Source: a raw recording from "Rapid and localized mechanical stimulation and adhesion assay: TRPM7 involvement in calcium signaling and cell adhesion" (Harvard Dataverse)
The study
The authors vibrate a soft gel beside human umbilical vein endothelial cells (HUVECs) with a glass probe and image intracellular calcium. One series varies the gel coating; another compares siRNA treatments.

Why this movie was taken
It is one of many single-field recordings in the coating series, made to compare cells on differently treated gels. Here the 20 kPa polyacrylamide gel had 5% of the normal fibronectin and no crosslinker; no siRNA. Left: DIC. Right: same field, YPet/ECFP ratio of the Cameleon FRET sensor (higher = more calcium), log colour scale: blue <=1.5, cyan 2.0, green 2.7, yellow 3.7, red >=5. Brightness follows sensor fluorescence; colour in dim areas is unreliable. 40x widefield, 37 C; pixel size not recorded (about 0.4 µm, inferred). 17 unevenly spaced frames at 0, 30, 60, 90, 120, 202, 207, 217, 227, 237, 247, 257, 267, 297, 327, 357 and 387 s. The stimulus (about 207 Hz, brief, probe about 6 µm from the cell edge) fell between frames 5 and 6, while imaging was paused; the vibration is not filmed and the probe position is not logged. Fluorescence was smoothed and background-subtracted, with no bleach or drift correction.

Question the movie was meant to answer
Does the calcium ratio differ before and after the vibration in a cell on this coating, and if so where and when?

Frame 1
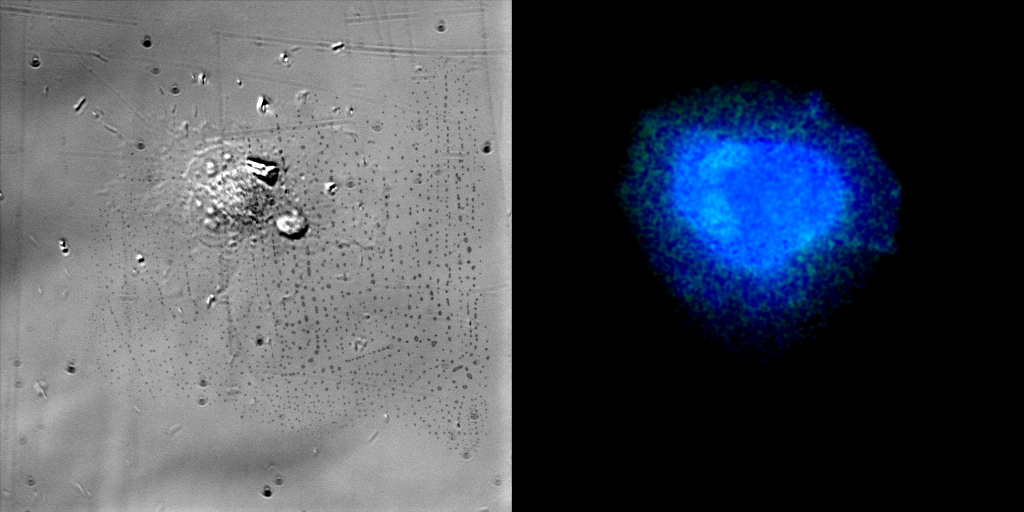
A single HUVEC, an endothelial cell from a vein lining, sits on a soft gel carrying little fibronectin. Its integrins should grip that fibronectin and couple the gel to the actin cortex, so sparse ligand probably means fewer adhesions to pass on a vibration. In endothelial cells generally, pumps in the plasma membrane and ER keep cytosolic calcium near 100 nM. In HUVECs on fully coated gels, a similar vibration opened stretch-activated channels, and IP3 then released ER stores [PMC3203865]. When the Cameleon binds calcium it folds, bringing ECFP closer to YPet and raising the ratio. The experiment asks whether shaking the gel beside this cell triggers such a rise, and where.

The cell now appears at rest: the ratio is low throughout its thick centre (about 1.7), with no hot spot or wave front. A two-lobed crescent along one side reads slightly higher (about 1.8). It overlies two smooth, thinly outlined lobes in DIC, each holding a few round bodies, beside a coarsely granular mass. These lobes may be nuclei with nucleoli, or vacuolated cytoplasm; either could shift the ratio without a calcium difference. The cell has spread despite the sparse coating. Sensor signal in its thin margin is too weak for its speckled ratio to count as local calcium activity.

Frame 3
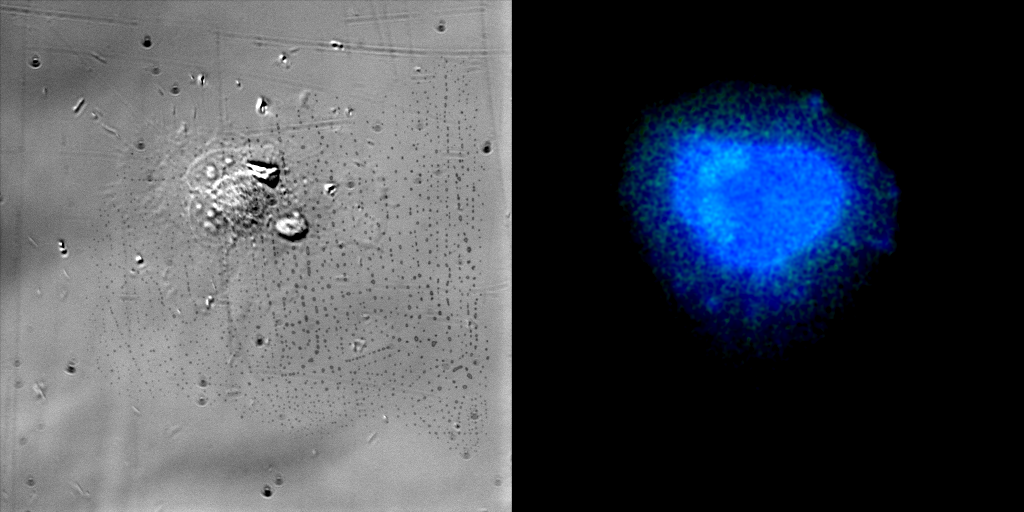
The cell holds its calcium steady before any vibration. Across three samples (by the recording's timetable, 0, 30 and 60 s), the Cameleon ratio in the thick centre stays within 1% of 1.69, with no rise or spreading front. Pumps in the plasma membrane and ER are probably matching a slow inward leak. Some endothelial cells oscillate spontaneously, and transients much longer than the 30 s sampling should have shown up here, but a puff of a few seconds could fall between samples.

The slightly higher crescent keeps its place and strength over the two smooth lobes, which argues against a passing local calcium release. A lasting difference between regions fits better, such as nucleus against cytoplasm, cell thickness or autofluorescence. The margin's speckle reshuffles between samples without a pattern, as noise would.

The cell is not quite still. Relative to the gel particles around it, the round bodies near the flank beside the crescent creep inward by about 1 µm in 60 s, so that side is probably already starting to shorten.

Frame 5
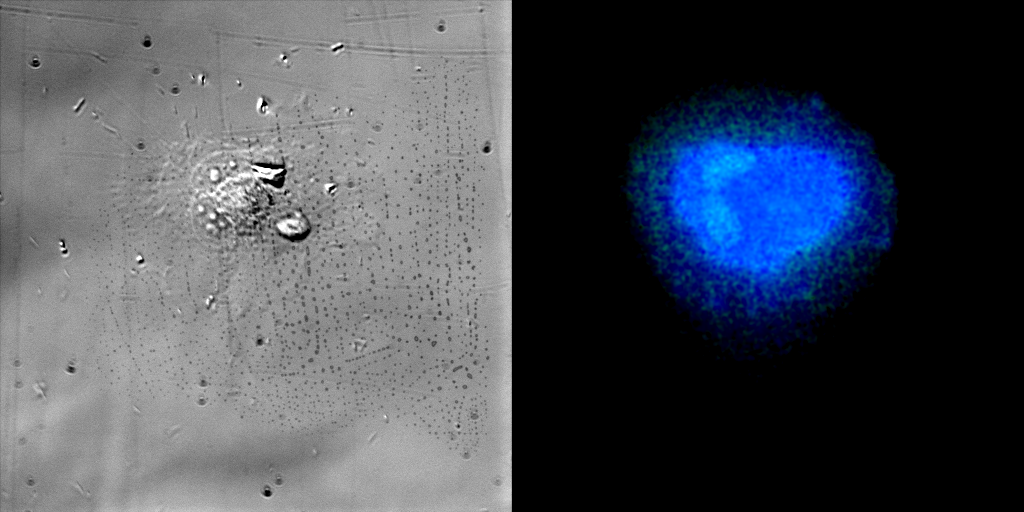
The cell keeps its calcium low up to the last sample before the vibration (120 s by the timetable), while its flank beside the crescent retracts faster. The round bodies there move inward about 0.6 µm between 60 and 90 s and about 1 µm between 90 and 120 s, and a particle riding on the body moves with them. The refractile object on the far side moves much less, so the flank is shortening toward the body rather than the whole cell sliding.

Stage drift cannot explain this, because particles on the surrounding gel shift back slightly over the last 30 s. They move together, near and far, so there is no sign that the gel is being pushed or stretched locally. Actomyosin contraction against sparse, slipping adhesions is the likelier cause, though myosin and adhesions are not imaged.

The Cameleon ratio shows no accompanying rise in the thick centre (1.67 at 120 s), so whatever moves the flank opened no sustained calcium pathway visible in these samples. The crescent looks slightly sharper but stays fixed over the two lobes, too steady to call a release. The pre-stimulus baseline is therefore quiet in calcium, though not in position.

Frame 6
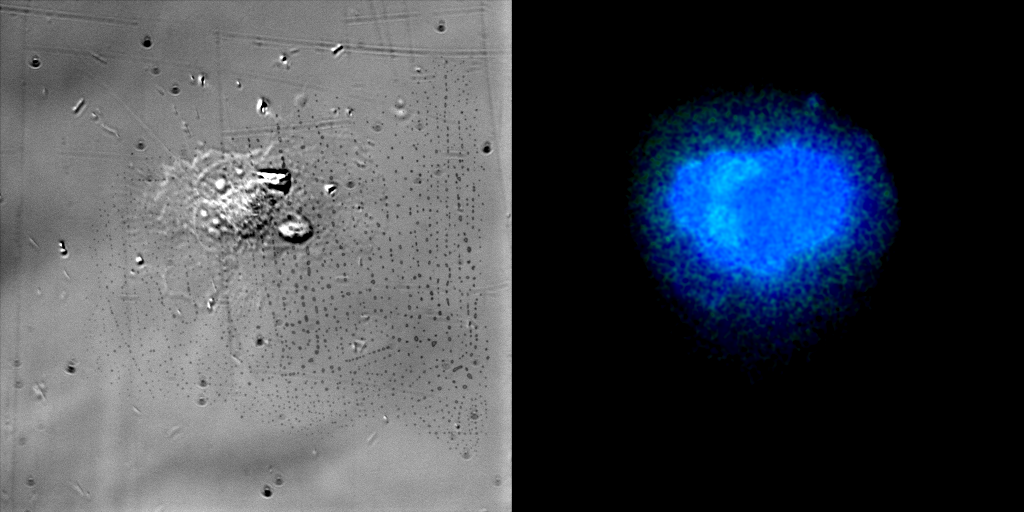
This is the first sample after the vibration (202 s by the timetable), and the cell shows no clear calcium response. The Cameleon ratio in the thick centre is about 1.71, some 2% above its last resting value, in the crescent as well as elsewhere. That exceeds the spread of the resting samples but is far below the 10% change an earlier study by the same method required to call a response [PMC3203865]. No sector of the cell edge stands out, so strong influx or store release is not under way. Imaging was paused for 82 s, but mostly to place the probe, and it resumed straight after the vibration. In other recordings of this series a local or cell-wide rise is already obvious in the first or second sample, so a large transient that came and went unseen is unlikely; a small, very brief one is possible.

The flank has retracted further: its round bodies lie about 4 µm further in than at 120 s, an average speed similar to that just before the pause. The margin there is now ragged, and thin straight lines run outward from it over gel the cell has left, probably retraction fibres still held by adhesions. The sensor-rich body has gained a notch on that side. The crescent travelled with the body, supporting a structural origin.

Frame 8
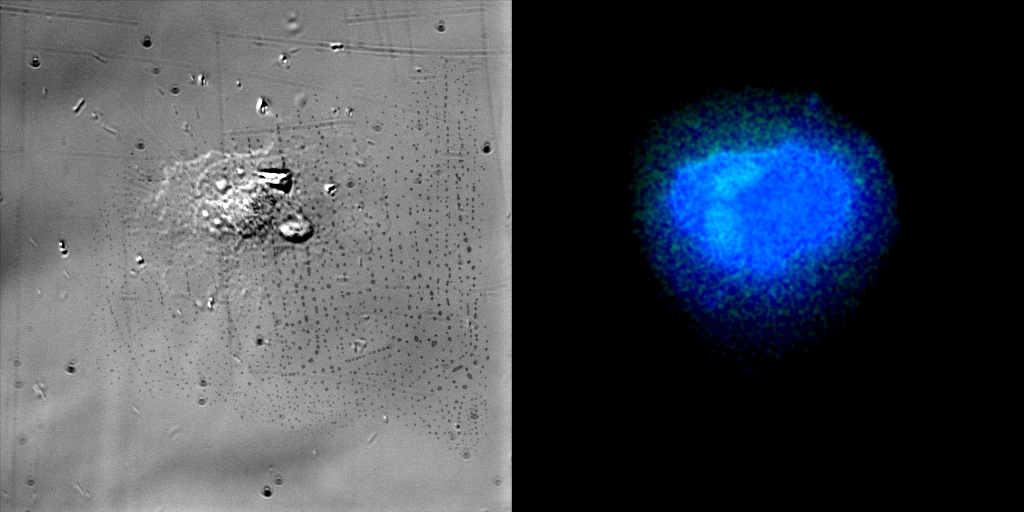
The cell mounts no calcium response in the 15 s after imaging resumed (202, 207 and 217 s by the timetable). The Cameleon ratio in the thick centre is back within its resting range by 207 s and stays there, so the small post-vibration rise lasted one sample. It could be the tail of a weak transient cleared by pumps in the plasma membrane and ER, but a 2% step could equally come from focus or noise. The crescent stays slightly elevated and sends out no front, and no hot spot forms in the thick centre.

The flank continues to retract slowly, its round bodies moving inward about 0.5 µm in 15 s relative to the gel. The notch in the sensor-rich body flattens and the ragged margin looks cleaner at 217 s. Part of that change is probably a small focus change, because the whole field shifts back at the same moment; the surrounding gel particles show no local relaxation. The steady inward creep fits a margin being drawn in by actomyosin, with thin fibres left along the gel outside it. The cell reshapes without a detectable calcium surge.

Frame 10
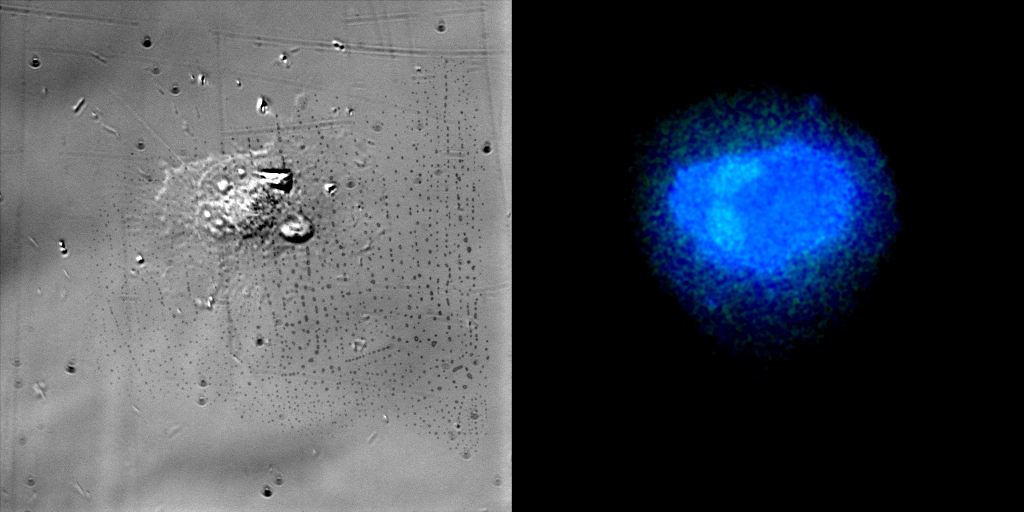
The cell keeps its cytosolic calcium low through another 20 s after the vibration (217, 227 and 237 s by the timetable). The Cameleon ratio in the thick centre changes by about 1%, with no hot spot or spreading front. Imaging has now covered 35 s since it resumed without a delayed wave, so sustained influx or slow, repeated ER release looks unlikely.

The retraction goes on at much the same pace. Measured against the gel particles, the round bodies near the flank move inward about 0.7 µm in 20 s, roughly 2 µm per minute, and the particle on the body moves with them more slowly. The flank margin now runs as a cleaner ridge, with a thin straight fibre reaching out from it. This steady speed suits adhesions giving way a few at a time under cortical tension better than a single elastic recoil from the vibration, which should slow down. The crescent still follows the body's shape without brightening or spreading, again favouring a structural origin over local calcium release.

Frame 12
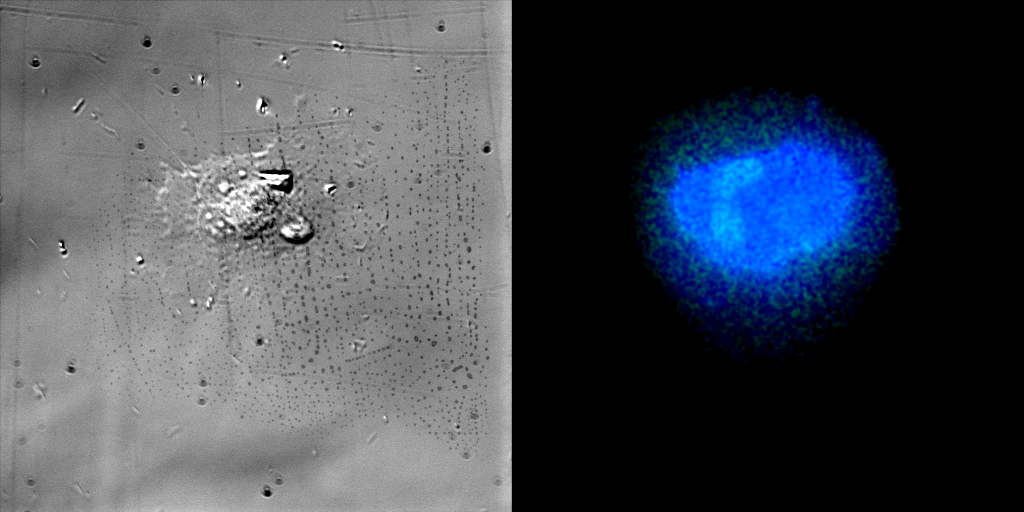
The cell still shows no calcium response about 55 s after imaging resumed (237, 247 and 257 s by the timetable). The Cameleon ratio in the thick centre stays near its pre-vibration level, so pumps are probably still balancing a small leak. The crescent's lower arm narrows and fades slightly by the last sample, and the body's edge opposite the retracting flank gains a faintly higher patch while the flank edge dips. These changes are close to sample-to-sample variation, have no spreading front, and pair in the way a slight offset between the YPet and ECFP images would produce, so neither is convincing evidence of calcium release.

The flank keeps moving inward at just under 2 µm per minute, and the margin draws closer to the smooth lobes. The granular body changes little in texture between samples, though the shading across it has been deepening since the first frames, as expected if the shortening cell is becoming thicker. The round bodies inside the two lobes keep their arrangement, so the lobes are carried along as whole structures.

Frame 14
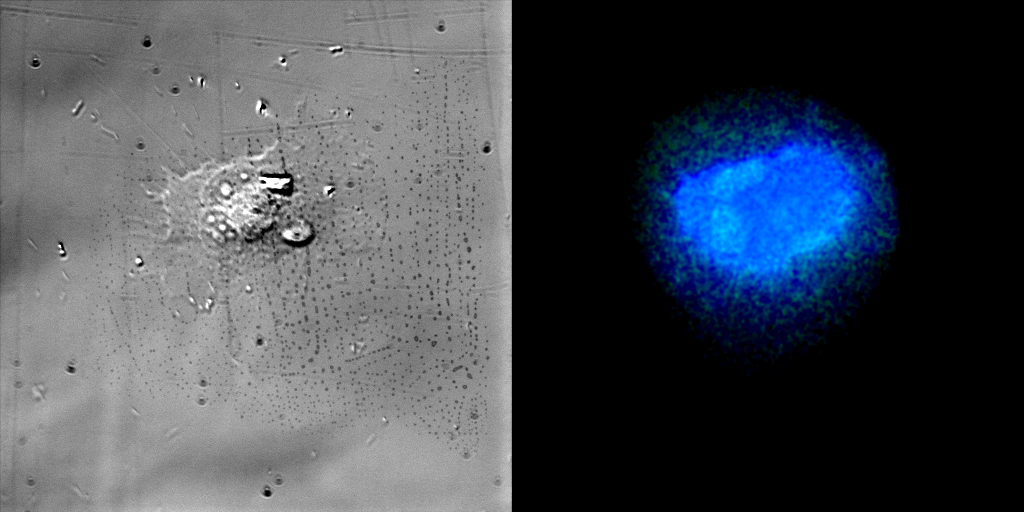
The cell continues to retract without a clear calcium response. From 257 to 297 s by the timetable the round bodies near the flank move inward about 1 µm relative to the gel, no faster than before. The larger jump seen at 297 s is mostly the whole field moving: gel particles near and far shift by the same amount, so neither a local push nor a relaxing gel is needed.

The flank margin now forms a crisp ridge, scalloped between pointed corners, and more than one thin straight fibre runs outward from it. Concave arcs between anchored points are typical of an edge under tension that holds on at a few adhesions, and the lines are probably retraction fibres, the membrane strands that moving cells leave behind [PMC9786993]. The round bodies stand out more clearly, partly because focus changed with the field shift.

The Cameleon ratio rises faintly along the body's edge opposite the flank, while the flank gains a thin lower-ratio rim. Opposite changes on opposite edges suit a slight mismatch between the YPet and ECFP images better than local influx. The centre reads about 1.71, a fluctuation as large as the one just after the vibration, though the 30 s gap could hide a brief transient.

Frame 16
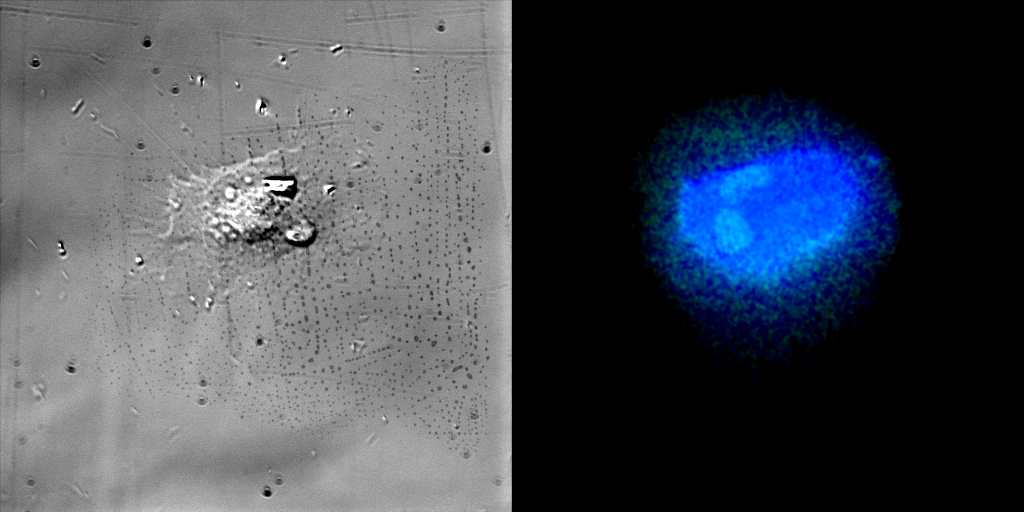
The cell keeps pulling inward without a cell-wide calcium rise, 155 s after imaging resumed (297, 327 and 357 s by the timetable). Relative to the gel, the round bodies near the flank move about 1.4 µm by 327 s and another 1 µm by 357 s. The flank margin draws in with them, thin fibres stretch from its corners, and the body's contents stay as sharply defined as before. Slipping or release of sparse adhesions under actomyosin tension fits best, since surrounding gel particles show only a shift shared by the whole field.

The gap between the crescent's two lobes now stands out more, the lower one compact and slightly higher in Cameleon ratio, while the centre reads slightly lower. Each patch sits over one of the two smooth lobes seen in DIC, which favours a structural difference, perhaps nucleus against cytoplasm, over calcium release, though one sample cannot exclude a small local rise. The ratio also falls along the flank edge and rises along the opposite one, as misalignment between the two emission images would produce.

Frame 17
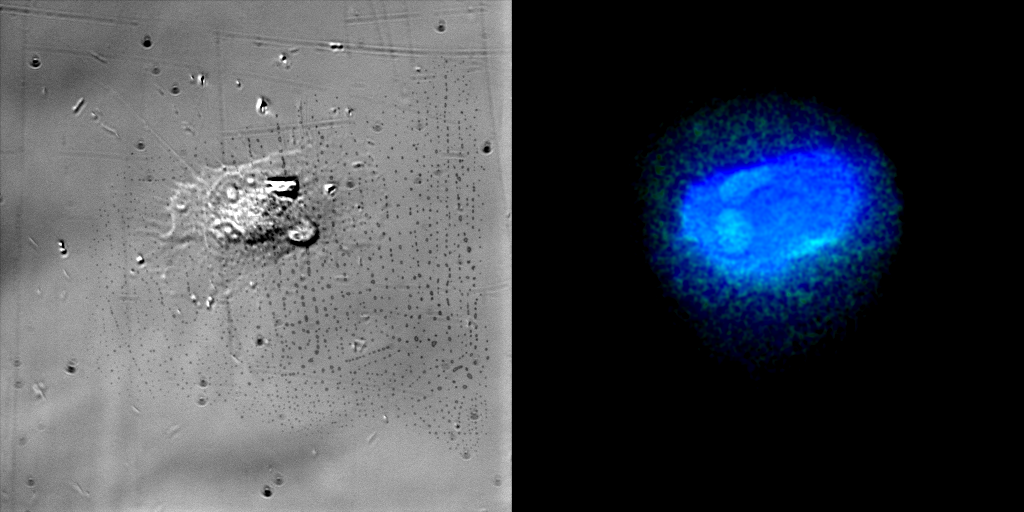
The cell ends the recording without a cell-wide calcium rise, about 185 s after imaging resumed. The Cameleon ratio in the thick centre is about 1.70, inside the range it has held since the vibration. A higher streak (up to about 1.95) has strengthened along the body's edge opposite the retracting flank, over the refractile rounded object in DIC, while the low rim along the flank has become clearer. An offset of under 1 µm between the YPet and ECFP images would account for most of that pairing, and the object's steep edge could sharpen it; still, the final sample cannot exclude a small local rise.

The crescent's two patches keep their places over the two smooth lobes, the lower slightly higher, so a brief release is unlikely. The round bodies near the flank have moved another 0.9 µm inward since the last sample, bringing their total to about 12 µm; the refractile object has moved only about 4 µm. The cell has therefore shortened from one side, leaving thin fibres outside its margin.

This cell shows no convincing calcium response to the vibration, and one cell cannot show that sparse fibronectin is the reason.

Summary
An endothelial cell keeps cytosolic calcium low by pumping it out of the cell or into the ER. In fully coated HUVECs vibrated the same way, influx through stretch-activated channels triggers IP3-driven ER release, and this needs actin and actomyosin tension [PMC3203865]. Here (timetable times) the HUVEC rested from 0 to 120 s with a Cameleon ratio of 1.67–1.69 in its thick centre. At 202 s, the first sample after the vibration, the centre read 1.71, and by 207 s it was back in the resting range. It stayed between 1.68 and 1.71 to 387 s, with no wave or cell-wide rise.

The cell's shape was less steady. The flank beside the slightly higher crescent was already creeping inward before the vibration and retracted almost continuously afterward, at roughly 2 µm per minute. Its round bodies moved about 12 µm in all relative to the gel particles, while the far side moved about 4 µm. The margin became a scalloped ridge with thin fibres left outside it, as in a cell contracting against a few remaining adhesions. Jumps such as the one at 297 s were mostly the whole field shifting.

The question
The movie answers for this cell: the calcium ratio does not differ convincingly before and after the vibration, anywhere. The 2% step at 202 s is far below the 10% that an earlier study by the same method required for a response [PMC3203865], lasted one sample, and was matched by a fluctuation at 297 s. A streak opposite the retracting flank, faint at 297 s and strongest at 387 s, is the clearest local change. It is paired with a low rim on the other edge, so channel misalignment of under 1 µm explains most of it. Other recordings of the series show what a response looks like. A fully coated cell more than doubled its ratio, from about 2.3 to 5, by its first sample and took minutes to recover. One low-fibronectin cell showed a clear local rise at one edge that was gone within about 25 s, and another a weaker one gone sooner. Because imaging resumed straight after the vibration, a large missed transient is unlikely, but a small, very brief one cannot be excluded. One cell cannot show what the coating did.

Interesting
1. The cell retracts steadily, starting before the vibration, without a detectable calcium rise. Rho-kinase can promote contraction by inhibiting myosin phosphatase, without a large calcium rise. Surrounding gel particles show no local deformation, which weakens the idea of a pushed or relaxing gel. Confidence is high for the movement and its early start, moderate for contraction. Embedded beads for traction mapping, with a Rho-kinase inhibitor and no-probe controls, would test it.

2. The crescent is two patches from the start, lying over two smooth, outlined lobes that each hold a few round bodies. These look like two nuclei, or one lobed nucleus, with nucleoli; vacuolated cytoplasm is the alternative. A nuclear difference in sensor behaviour, thickness or autofluorescence could then give the higher ratio. Confidence is moderate that it is not a calcium release, low for the identity. A nuclear dye, a calcium-insensitive FRET control and confocal imaging would separate these.

3. This cell's resting ratio, about 1.7, is lower than in the companion recordings examined (about 2.0 to 2.5), including one on the same coating and day. A poorly responsive sensor, autofluorescence or an unhealthy, detaching cell could cause that, and could also hide a response. This is a guess. A viability dye and a final ionomycin or histamine challenge would show whether the cell and its sensor could respond.

